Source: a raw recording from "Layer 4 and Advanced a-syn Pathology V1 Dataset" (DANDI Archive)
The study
Alpha-synuclein preformed fibrils, which seed Lewy-like aggregates, were injected into mouse primary visual cortex (V1), and neuronal calcium was imaged there in vivo months later. The file does not say whether this mouse (1780) got fibrils or was a control.

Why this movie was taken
It is one of many runs collected to follow layer 4 activity 3-6 months after injection; nobody chose it for what it shows. Live Scnn1a-Cre:GCaMP8s mouse, 3 months after injection, two-photon, 300 µm deep. GCaMP8s, targeted mainly to layer 4 excitatory neurons, brightens when they fire; it does not label aggregates. The run is labelled DG, read as drifting gratings; stimulus times are not stored. Left: fluorescence, fixed contrast. Right: same field, dF/F above each pixel's 30th percentile, black 0% to white +54%; fine speckle is noise, embossed edges are tissue motion. Excerpt of raw frames 228-827 of 1500 (10 Hz), 4 averaged per frame: 150 frames, 0.4 s apart, clip clock 0-59.6 s. Frames rigidly aligned (largest shift 4 px), smoothed; bleaching not corrected. Scale not recorded; view may be rotated or mirrored.

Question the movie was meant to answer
Does calcium fluorescence change in this field during the visual stimulation run, and if so where, when and in how many cells?

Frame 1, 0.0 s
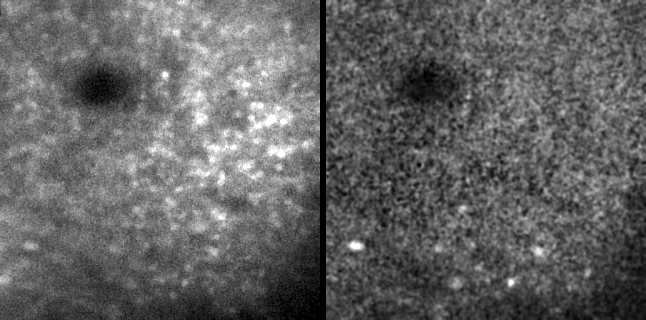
Layer 4 excitatory neurons in V1 are the main cortical target of visual thalamic input, and they pass that drive on to layers 2/3. When they spike, calcium enters through voltage-gated channels and binds GCaMP8s, which brightens quickly and then fades as calcium is cleared, so each flash is an indirect report of firing. Drifting gratings should recruit neurons according to their tuning, giving brief, scattered responses. The wider study asks whether alpha-synuclein seeding alters this activity, but this mouse's treatment is unknown and any aggregates are unlabelled.

At the start, only a sparse subset is active. About three compact spots stand clearly above their own baselines, with a few fainter ones nearby, all in the part of the tissue far from the dark oval, which is probably a blood vessel lacking indicator. They are probably somata, although without a scale large processes cannot be excluded. The densest group of bright profiles shows no distinct cell-shaped rise in the close-up, so their brightness more likely reflects indicator level, resting calcium or focus than firing now. Diffuse grey there could be neuropil activity, slow drift or noise. With no stimulus times, these signals could be grating-evoked or spontaneous.

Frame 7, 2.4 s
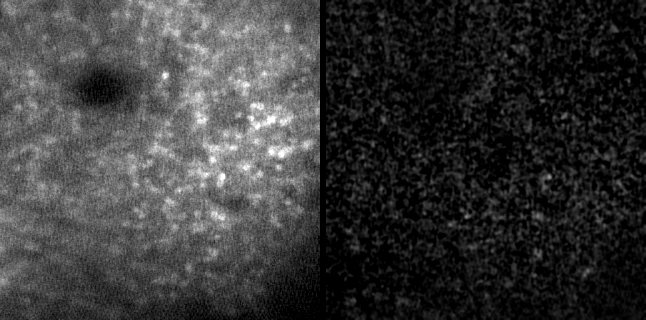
The few active neurons fire in brief, staggered bouts, with no sign of the population switching on together. The brightest spot, in the sparsely labelled tissue far from the vessel, fades over about 2 s. In V1, GCaMP8s falls to half in about 0.14 s once a response ends [PMC10060165], so this slow fade means firing tapered off rather than stopped. A different small profile near the dark tissue edge peaks around 0.8-1.2 s and then weakens; another beside the vessel brightens briefly at 1.6 s. The densely labelled group still shows no clear transient until 2.4 s, when a faint spot emerges beside a small dark gap.

The diffuse signal eases from 0.4 s, and between 2.0 and 2.4 s it falls by a further 10% in one step across the field. Noise and gradual bleaching do not explain this step, which revises two readings of the earlier grey. A shared drop in neuropil calcium is possible, and GCaMP8s is fast enough to follow one, but a change in laser power, detection or focus could do the same. The vessel interior falls by the same fraction as its surroundings; its light is probably haze from nearby tissue, so it cannot serve as an indicator-free reference. The step should not be counted as many cells falling silent.

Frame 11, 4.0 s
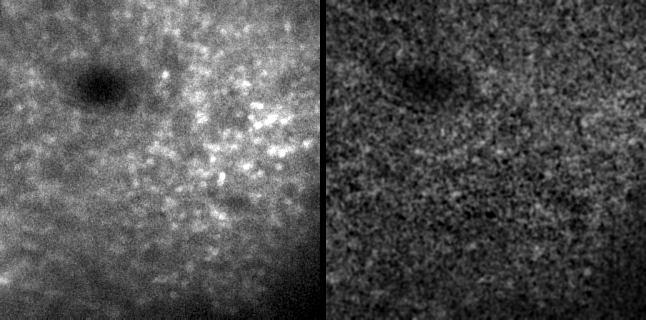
The dominant event is a fast, field-wide rise in GCaMP signal, not a set of single neurons switching on. The tissue stays at its low level until 3.2 s, then brightens by about 13% within one 0.4 s step and is a little brighter at 4.0 s. The contrast of the labelled cells grows only about 5% while the whole field gains about 15%, so most of the added light is diffuse. A plain increase in laser power or detector gain should have scaled both alike. Synchronous calcium entry into layer 4 dendrites and axons, in or out of the focal plane, could produce it, driven by a grating or by arousal; strong neuropil signals are known with these indicators [PMC10060165]. A small depth shift that brings brighter neuropil into view remains possible. The vessel interior brightens by the same fraction as its surroundings, probably because it is filled with haze from them.

Just before this, one bright elongated profile beside the small dark gap stands out at 2.4-2.8 s and is gone by 3.2 s, consistent with one brief bout of firing. Part of the densely labelled group is slightly brighter at 4.0 s, but too weakly, against the shared rise, to count as cells responding.

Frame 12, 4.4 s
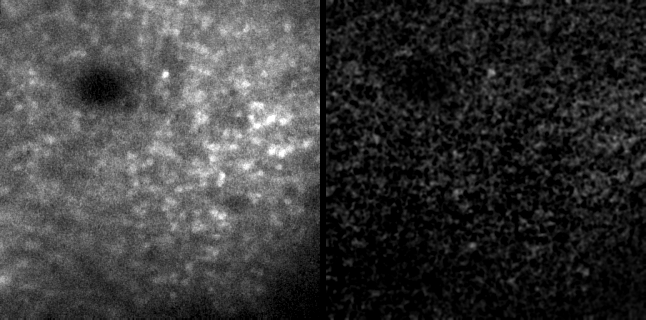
The field-wide rise in GCaMP signal ends almost as abruptly as it began. Within 0.4 s about two-thirds of it is lost, so the whole episode lasted only about a second. Layer 4 dendrites and axons could produce this if a brief shared volley stopped and calcium was cleared: in V1, GCaMP8s typically falls to half in about 0.14 s after a response [PMC10060165], so a fall this fast is within its reach. The labelled cells stand out better as the diffuse light drops, but their fine detail is no sharper than before. That fits loss of a diffuse glow and gives no sign of lateral movement; a change in focal depth is still possible.

Against this darker background, the sharp spot beside the vessel that flickered at 1.6 s again stands slightly above its own baseline. It is probably a bright process or small soma that has just fired, although so sharp a structure can also change brightness with a slight shift. The densely labelled group keeps only a weak, diffuse elevation at its outer side, with no clear cell-shaped response.

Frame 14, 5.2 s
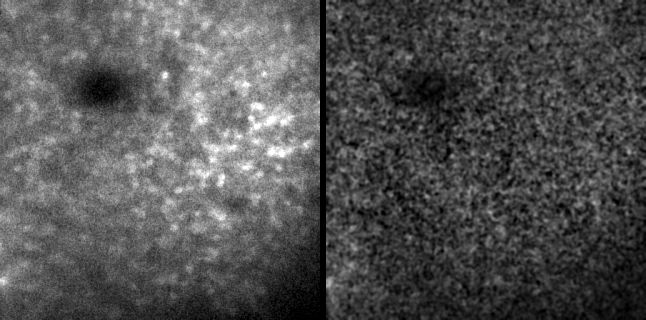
The GCaMP signal rises across the tissue a second time, with most of the increase arriving in one step between 4.8 and 5.2 s, less than a second after the first episode ended. Again the contrast of the labelled cells grows much less than the diffuse light around them, so a simple gain change is unlikely, and the vessel interior brightens in proportion to its surroundings. A shared volley in layer 4 dendrites and axons could recur like this. Profiles in the densely labelled group look slightly softer at 5.2 s, which the first episode did not show, so a small brain movement, perhaps from the animal moving, may accompany this one. Movement and arousal-driven activity can occur together, and softening alone would not add light.

Individual firing remains sparse. The spot that stood out beside the vessel at 4.4 s no longer does by 4.8 s, consistent with one brief bout. Two faint profiles in the tissue farther from the vessel rise at 4.8 s, one already visible at 4.4 s and one at the place of the neuron that was brightest at the start, but neither is distinct at 5.2 s. A patch at the field's edge brightens last; tissue shifting into view could explain it.

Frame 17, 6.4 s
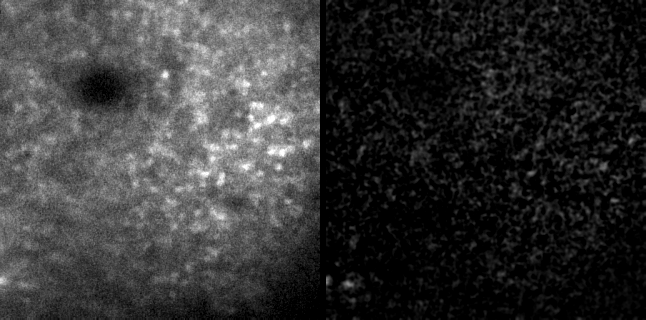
The second field-wide episode ends by 6.4 s, and two local signals outlast it. GCaMP signal stays high through 5.6 s, eases slightly by 6.0 s, then drops in one step. Profiles are already crisp again at 5.6-6.0 s while the tissue is still bright, so sideways blur does not explain the elevation. Shared neuropil activity or a shift in depth remain possible.

The patch at the field's edge, which I put down to tissue shifting into view, now looks more like a calcium transient. Two adjacent profiles there, probably somata or processes, stand out by 5.6 s. The inner one, clear of the border, is still about 25% above its surroundings at 6.4 s, when the shared signal has gone, which points to continued local firing, though motion may stretch the shape.

One compact profile at the outer side of the densely labelled group rises at 6.0 s to about 23% above its surroundings and remains raised at 6.4 s. After the earlier bout beside the small dark gap, it is the second plausible single-cell response in this group. Its neighbours show no comparable rise, so recruitment stays sparse.

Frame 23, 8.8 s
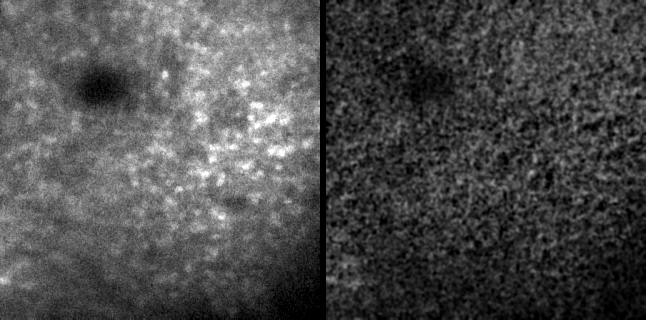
Individual firing subsides first, and then the shared GCaMP signal returns in uneven steps. The compact profile in the densely labelled group stays raised through 6.8 s and is barely visible at 7.2 s. A decline over about a second is longer than GCaMP8s clearance alone, so its spiking probably tapered off, which still supports a single-cell response. The bright spot beside the vessel is weakly raised at 6.8-7.2 s, which could be a few spikes or a slight shift of so sharp a structure.

The tissue reaches its lowest level so far at 7.2 s, rises modestly by 8.0 s, dips at 8.4 s and brightens by about 17% from that low by 8.8 s, with the vessel interior keeping pace. Repeated volleys in layer 4 dendrites and axons could do this, but streaked edges in the dense group at 8.0 s show that movement contributes. The spacing is too irregular to infer a grating rhythm.

The edge patch looks dim at 7.2 s only because everything around it has dimmed: its inner profile is still about 20% above its neighbours there and falls to about half that by 8.8 s, as the shared rise peaks. This separation in time supports firing of its own.

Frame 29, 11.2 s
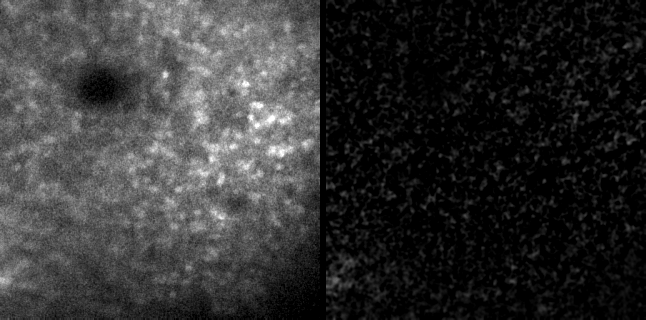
The shared GCaMP signal fades in two stages, with no clear cell-by-cell recruitment in the densely labelled group. It falls from 8.8 to 9.6 s, partly recovers at 10.0 s, then declines stepwise to near baseline by 11.2 s. The recovery is uneven: it is strongest in tissue beyond the densely labelled group, away from the edge patch, and lingers there at 10.4 s. A simple change in laser power or gain should scale the whole field, so this gradient points to regional neuropil activity or a tilt in focus. The gradual final fall suits waning input with calcium clearance, but slow depth drift could look the same.

Two faint profiles in the sparsely labelled tissue near the vessel appear at 10.4 s and are gone by 10.8 s; they may be brief single-cell responses, but are barely above noise.

The edge patch has a compact spot at 9.2 s, vanishes by 10.4 s, and faintly returns at 11.2 s while other tissue is at its lowest. That weakens my link between it and the shared rise, leaving local firing or edge motion.

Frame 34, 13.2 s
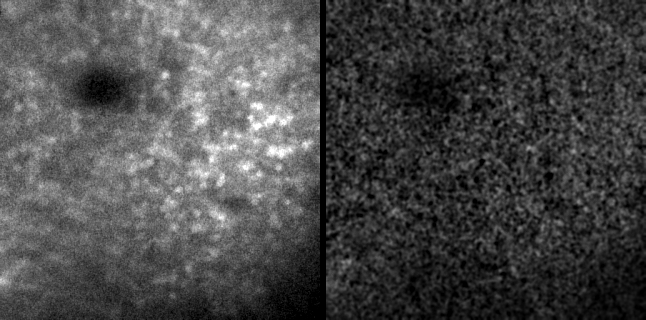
Two different patterns of GCaMP signal follow each other here, and neither shows clear recruitment of individual cells. From 11.6 s the signal builds mainly at the outer side of the densely labelled group and in tissue beyond it. It is strongest at 12.0 s, persists in a narrower zone at 12.4 s and is nearly gone by 12.8 s. Calcium entering local layer 4 dendrites and axons could produce this regional rise, and a gain change should not. Tilt or depth shift remains possible, since the zone meets the field's edge and shows no distinct cell bodies.

By 13.2 s the tissue brightens almost evenly, by about 9% within one 0.4 s step. That abruptness, streaked edges and a clear softening of fine detail show that movement accompanies this rise, perhaps alongside shared neuropil activity.

The patch at the opposite edge sharpens to a compact spot at 12.4 s and weakens by 12.8 s, before the field-wide rise. This timing modestly favours local firing there, though edge motion is not excluded.

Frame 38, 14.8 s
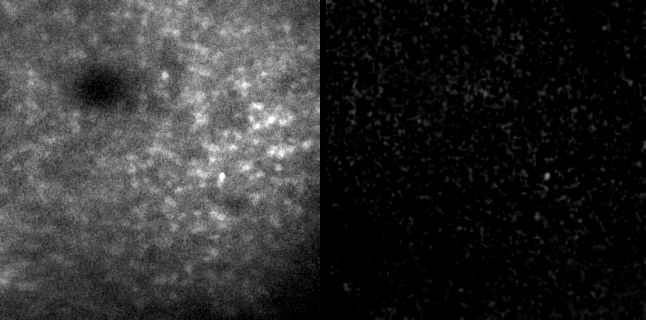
One neuron or process in the densely labelled group gives the clearest individual response so far. A compact profile beside the small dark gap, at the same place as the brief bout at 2.4-2.8 s, is not distinct at 13.2 s, stands out by 13.6 s, is highest at 14.0-14.4 s and drops by 14.8 s. This quick rise, plateau and fall fit a train of spikes lasting about a second, followed by calcium clearance, and the return to the same spot suggests one cell firing again. It stays sharp and fixed while the shared signal changes, and its neighbours do not rise with it, so movement or gain is an unlikely cause.

The field-wide GCaMP signal is highest at 13.6 s, eases through 14.4 s, then falls sharply by 14.8 s. As before, shared neuropil activity and a change in focal depth cannot be separated.

The edge patch brightens broadly at 13.6 s, resolves into two or more spots at 14.0 s and fades by 14.8 s. Its compact spots are clearest as the shared signal is already easing, which again favours local firing, though edge motion remains possible.

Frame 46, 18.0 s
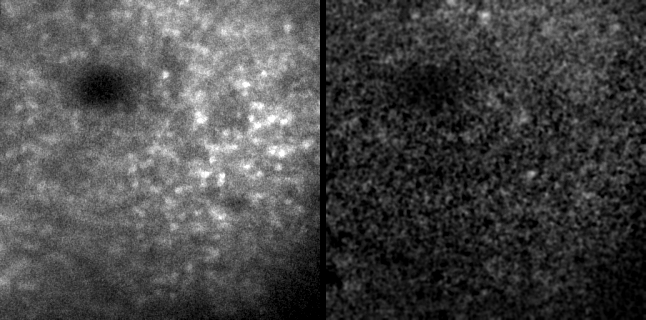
The burst in the neuron or process beside the small dark gap ends, and a close neighbour takes its turn. The first profile is still raised at 15.2 s but indistinct by 16.0 s, a slow decline for GCaMP8s that suggests some spiking continued after the peak. At 18.0 s a separate compact profile next to it stands above the shared signal. It is probably starting its own bout, so nearby layer 4 cells may fire at different times, though one frame is thin evidence. Fainter spots between the vessel and the dense group, and near the field's edge, are less certain.

GCaMP signal on the outer side of the dense group rises again at 15.2 s, then the whole field falls to its low by 16.0 s. The next shared rise comes in two parts: a modest step peaking at 16.8 s, a dip at 17.2 s, then a sharper step of about 8% by 17.6 s. By 18.0 s it is strongest in tissue on one side of the field, and the vessel interior has risen in proportion to its surroundings. Two waves of neuropil input could do this, and the unevenness argues against a gain step, but a change in depth or tilt remains possible.

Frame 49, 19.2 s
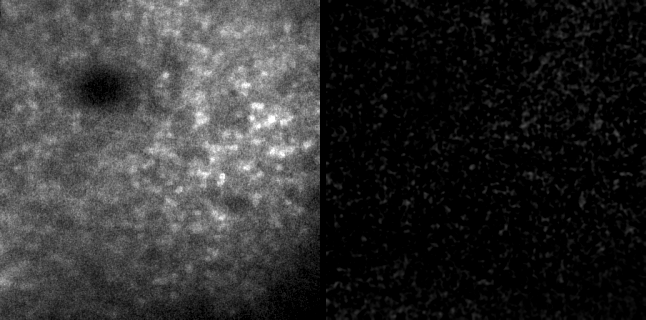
The shared GCaMP signal drains away and layer 4 returns to a quiet state, with no new individual response. Most of the fall comes in one step from 18.0 to 18.4 s, and the rest takes until 19.2 s. The last elevation, in tissue beyond the densely labelled group, is where the preceding build-up was strongest. A uniform gain change would not leave this gradient. Local dendrites and axons that were most active, or received input longest, could clear calcium last, but a tilted focus settling back would look similar.

The neighbour near the small dark gap is still faintly raised at 18.4 s and lost by 18.8 s. It now spans two frames, and its fading over less than a second fits a brief bout, probably of a few spikes. The shared drop contributes, so this modestly strengthens the case for separate firing. The fainter spots toward the vessel and at the field's edge also linger to 18.4 s, then disappear.

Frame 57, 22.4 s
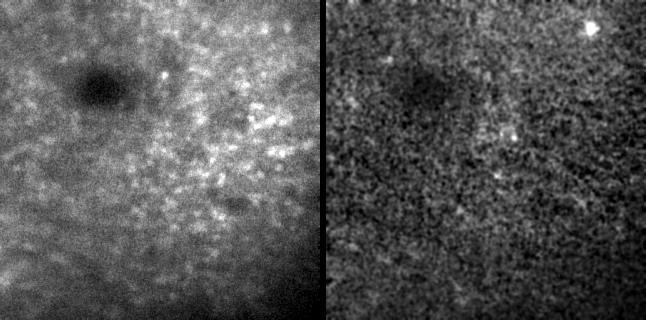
After several quiet seconds broken by one brief shared flicker, one neuron fires strongly as the shared GCaMP signal returns. The field brightens by about 9% at 20.0 s and is back down at 20.4 s, with no cell standing out. A compact profile, probably a soma, in tissue beyond the densely labelled group is not distinct at 22.0 s but is about 40% above its surroundings at 22.4 s. A rise within 0.4 s fits a burst of spikes opening calcium channels, which GCaMP8s is fast enough to report. It also appears in the fluorescence and far exceeds the surrounding rise, so gain change cannot explain it; its decay will test whether a structure merely moved into focus.

Smaller spots between the vessel and the dense group, and one beside the vessel, also emerge, perhaps a sparse subset sharing input. The tissue stays fairly low through 21.2 s and is clearly raised by 22.0 s, slightly more where the strong cell then appears; the vessel interior rises by the same fraction. Softer profiles and streaks in the dense group at 22.4 s indicate movement, making the weaker spots less certain.

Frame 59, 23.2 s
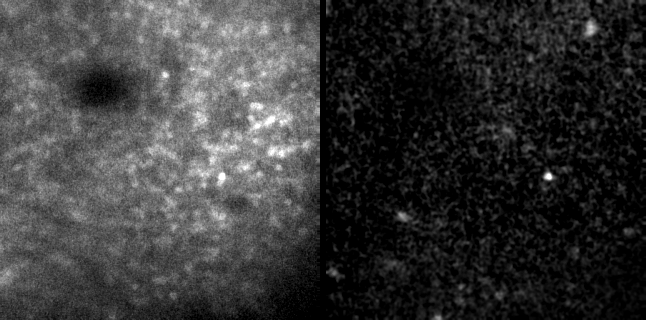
Activity passes from one neuron to another while the shared GCaMP signal drains away. The strong cell beyond the densely labelled group fades steadily and is still about 30% above its surroundings at 23.2 s. A decline this slow is longer than GCaMP8s clearance alone, so the cell probably kept firing at a falling rate, and a brief focus shift becomes less likely, though its outline softens at the end.

Meanwhile a compact profile near the small dark gap, probably a soma, appears at 22.8 s and brightens further by 23.2 s, also in the fluorescence. It climbs as its surroundings darken, so continued spiking is the likely cause. It lies at the same place as the bouts at 2.4-2.8 s and 13.6-15.2 s, so this is probably one cell or process firing again; the neighbour that rose at 18.0 s is a different profile.

A smaller profile in the sparsely labelled tissue also emerges, with weak spots at the field's edges. The minor spots seen at 22.4 s are mostly lost, leaving faint haze between the vessel and dense group. Recruitment remains sparse and staggered; grating-evoked and spontaneous firing cannot be separated.

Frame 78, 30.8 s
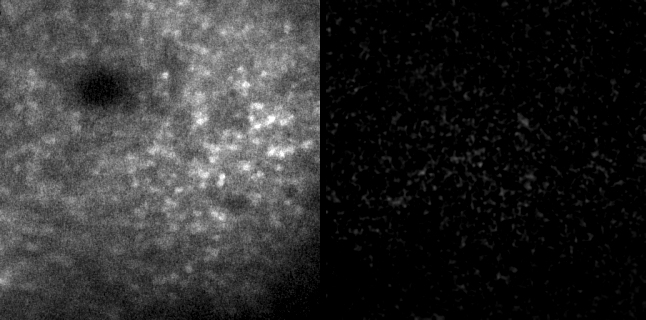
Layer 4 goes through its fullest recruitment so far, then falls quiet. The neuron near the small dark gap has largely faded by 25.2 s, fires a second bout peaking at 26.0 s and stays intermittently raised to about 28.8 s, far longer than GCaMP8s takes to clear, so it kept spiking.

Around 25.6-26.4 s at least six other profiles are raised with it. The strongest, in the sparsely labelled tissue far from the vessel, reaches about 60% above its surroundings at 26.0 s and fades over more than 2 s. Others nearby, one between the vessel and the dense group, and one at the outer side of the densely labelled group rise too; the last peaks near 26.4 s and fades by 28.4 s. They stand out most clearly at 26.4 s, after the shared signal has dropped, so they are not bright tissue riding on it. Shared input or local excitation could link them.

Another profile, on the vessel side of the dense group, appears at 29.6 s and leaves only a trace by 30.8 s. The edge patch stays raised from 24.4 to 28.4 s while the shared signal rises and falls, which supports a local source, perhaps repeated firing, although a slow edge shift could also last this long.

The shared signal peaks at 25.6 s and, about equally, at 30.0 s. By 30.8 s it is very low, consistent with quiet neuropil or a change in focal depth.

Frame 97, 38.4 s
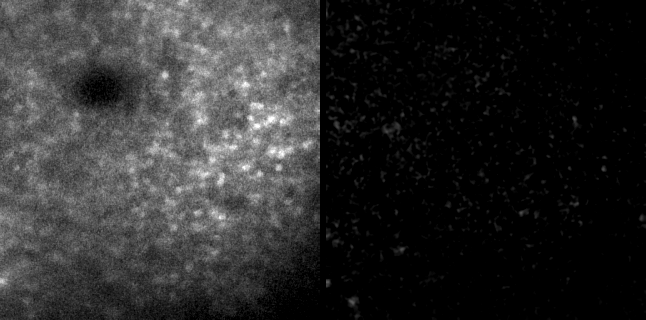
Layer 4 goes through further shared fluctuations in GCaMP signal, while individual firing stays sparse and shifts to the sparsely labelled tissue. One compact profile there, probably a soma or process, is raised at 32.0 s, when the field is otherwise dark, and is lost once the shared signal rises. That signal peaks at 34.0 s, is nearly gone by 34.8-36.0 s, climbs again to 38.0 s, and then falls by about 11% in one step at 38.4 s. Its strongest region shifts within the sparsely labelled tissue, which a uniform gain change would not produce; regional neuropil activity or a tilting focus could.

At 36.0 s, two profiles stand out against the quiet field. The one bordering the dense group remains at 37.2 s, suggesting repeated spikes; the sharp spot beside the vessel may partly reflect focus. The edge patch brightens by a similar amount at 34.0 s, with the shared peak, and at 37.2 s, when the shared signal is still near baseline. The second rise favours a local source; the first could be either. The dense group shows only tiny, uncertain spots at 38.4 s, so its bright labelling still does not mean strong firing.

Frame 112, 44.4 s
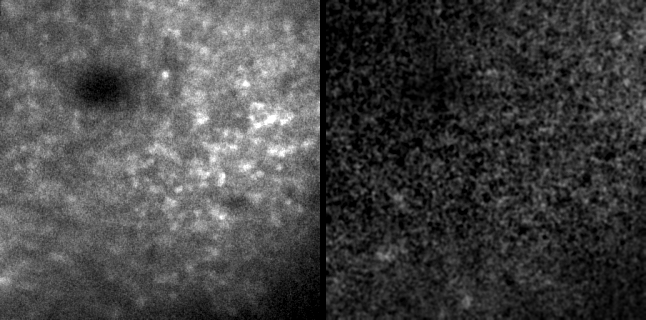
A pair of adjoining profiles in the sparsely labelled tissue far from the vessel gives the clearest local response, probably one or two neurons or a process firing together. They are about 30% above their surroundings at 41.6 s, weaker at 42.4 s and barely visible at 43.2 s. A decline over more than a second is slow for GCaMP8s, so spiking probably waned gradually. They outlast the shared signal and faintly return by 44.4 s, possibly a second bout. A compact spot between the vessel and dense group stands out only at 42.4 s, so it is less certain.

The shared GCaMP signal is up at 40.4 s mainly in tissue farther from the vessel, field-wide at 41.6 s, held mainly on the vessel and dense-group side at 42.4 s, and low at 43.2 s. The gradients at 40.4 and 42.4 s run in opposite directions and are smooth over much of the field, so a gain step caught mid-scan, which should leave a sharp line, does not explain them. Neuropil activity shifting across the tissue could, and so could a focal plane that tilts. The field brightens again by 12% in one step at 43.6 s and stays up at 44.4 s, strongest beside the dense group, with no added blur there to suggest movement.

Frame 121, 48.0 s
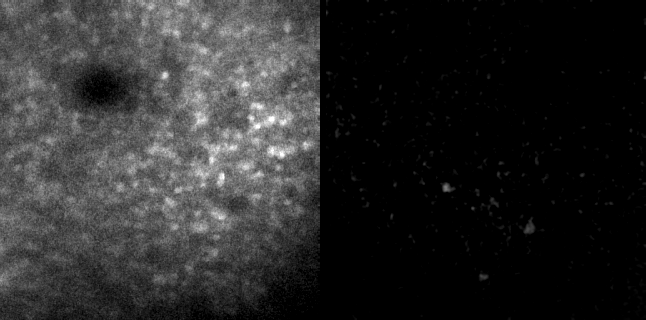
A strong shared rise in GCaMP signal comes with clear brain movement, and a small group of layer 4 cells fires as it ends. The field peaks at 45.2 s, about 16% above baseline and the highest since the opening second, while fine detail blurs more than at any other time so far. The animal may be moving or aroused, which can also drive neuropil activity. The shared signal collapses by 46.4 s.

The compact profile beside the small dark gap, at its usual place, is bright at 45.6-46.0 s, in fluorescence as well as dF/F. It stays raised through 46.8 s, after the shared signal has dropped, and is lost by 48.0 s, so movement does not explain it and spiking probably continued for over a second.

By 46.8 s four other profiles are also raised. One at the far field edge reaches about 40% above its surroundings and is down to about 11% by 48.0 s. The other three lie between the dense group and the sparsely labelled tissue and beyond the small dark gap. They look faint at 48.0 s because the whole field has darkened, but two keep most of their local rise, about 31% and 20%, and the third about half. These cells are therefore still firing. Shared input or local excitation could link them, but their different time courses suggest individual spiking rather than gain or focus.

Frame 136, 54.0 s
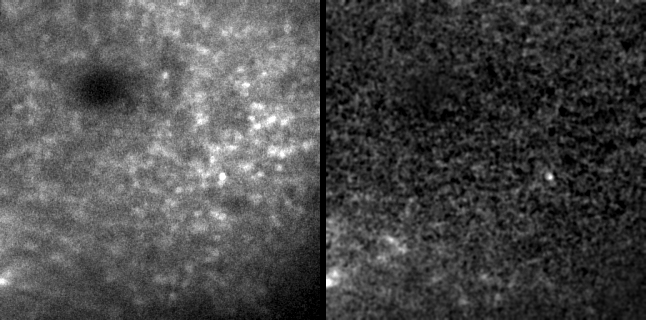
Layer 4 recruits a second group of cells at 49.2 s, quietens, and then fires again, most strongly at the edge patch and within the densely labelled group. The shared GCaMP signal is at its lowest at 48.4 s and about 18% higher by 49.2 s. Six or so profiles then stand out together: the profile beside the small dark gap, three cells still active from the bout at 46.8 s, another profile far from the vessel, and a spot in the edge patch. By 51.2 s the field is dark, although two of these cells keep a weak local rise. The one farthest from the vessel is raised more strongly again at 52.0-52.8 s, together with its neighbour, so these cells fire repeatedly.

The edge patch emerges at 52.0 s, holds at 52.8 s while the shared signal weakens, and is much brighter at 53.6-54.0 s, in fluorescence too. This suggests renewed or accumulating spiking, although the source touches the edge and motion could enlarge it. An elongated profile nearby also lights up, probably neighbouring somata or a process.

The sharp spot near the small dark gap rises at 53.6 s and far exceeds the field-wide rise at 54.0 s. It lies exactly where its earlier bouts occurred, so another spike burst in the same cell or process is more likely than a focus shift.

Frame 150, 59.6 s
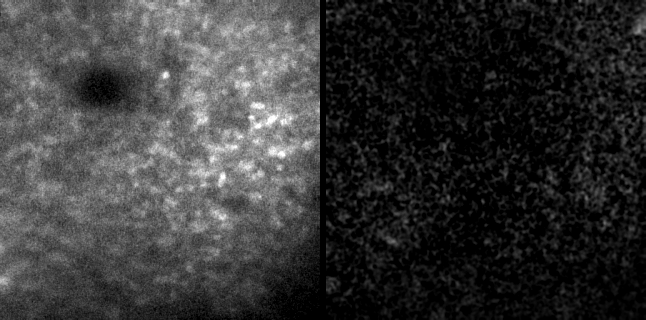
Firing shifts through a few scattered layer 4 cells before the field returns to quiet. The sharp spot near the small dark gap is highest at 54.4 s, is lost by 56.0 s, and returns more weakly at 58.8-59.2 s, when the shared GCaMP signal is low. The first decline, over more than a second, suggests tapering spikes; the return at the same place suggests another bout.

As the edge patch fades, several profiles farthest from the vessel rise together from 54.4 s, one where the strongest cell fired at 26.0 s. The shared signal climbs meanwhile to a peak at 55.6 s, about 12% above baseline, with softened detail at 56.0 s that indicates movement. At 56.0-56.4 s a bright profile with surrounding haze appears at the opposite side of the tissue; it outlasts the peak, so it is perhaps a local group sharing input. At 58.0 s a profile at the outer side of the dense group rises where one fired at 6.0 and 25.6 s. The elongated profile near the edge patch remains faintly raised to 59.6 s, too long for one brief burst, so it probably keeps spiking, unless depth drifted.

A weak shared rise at 57.6 s is gone by 58.4-58.8 s. Overall, small, changing subsets respond, and some return, but grating-evoked firing, spontaneous firing and any alpha-synuclein effect cannot be separated here.

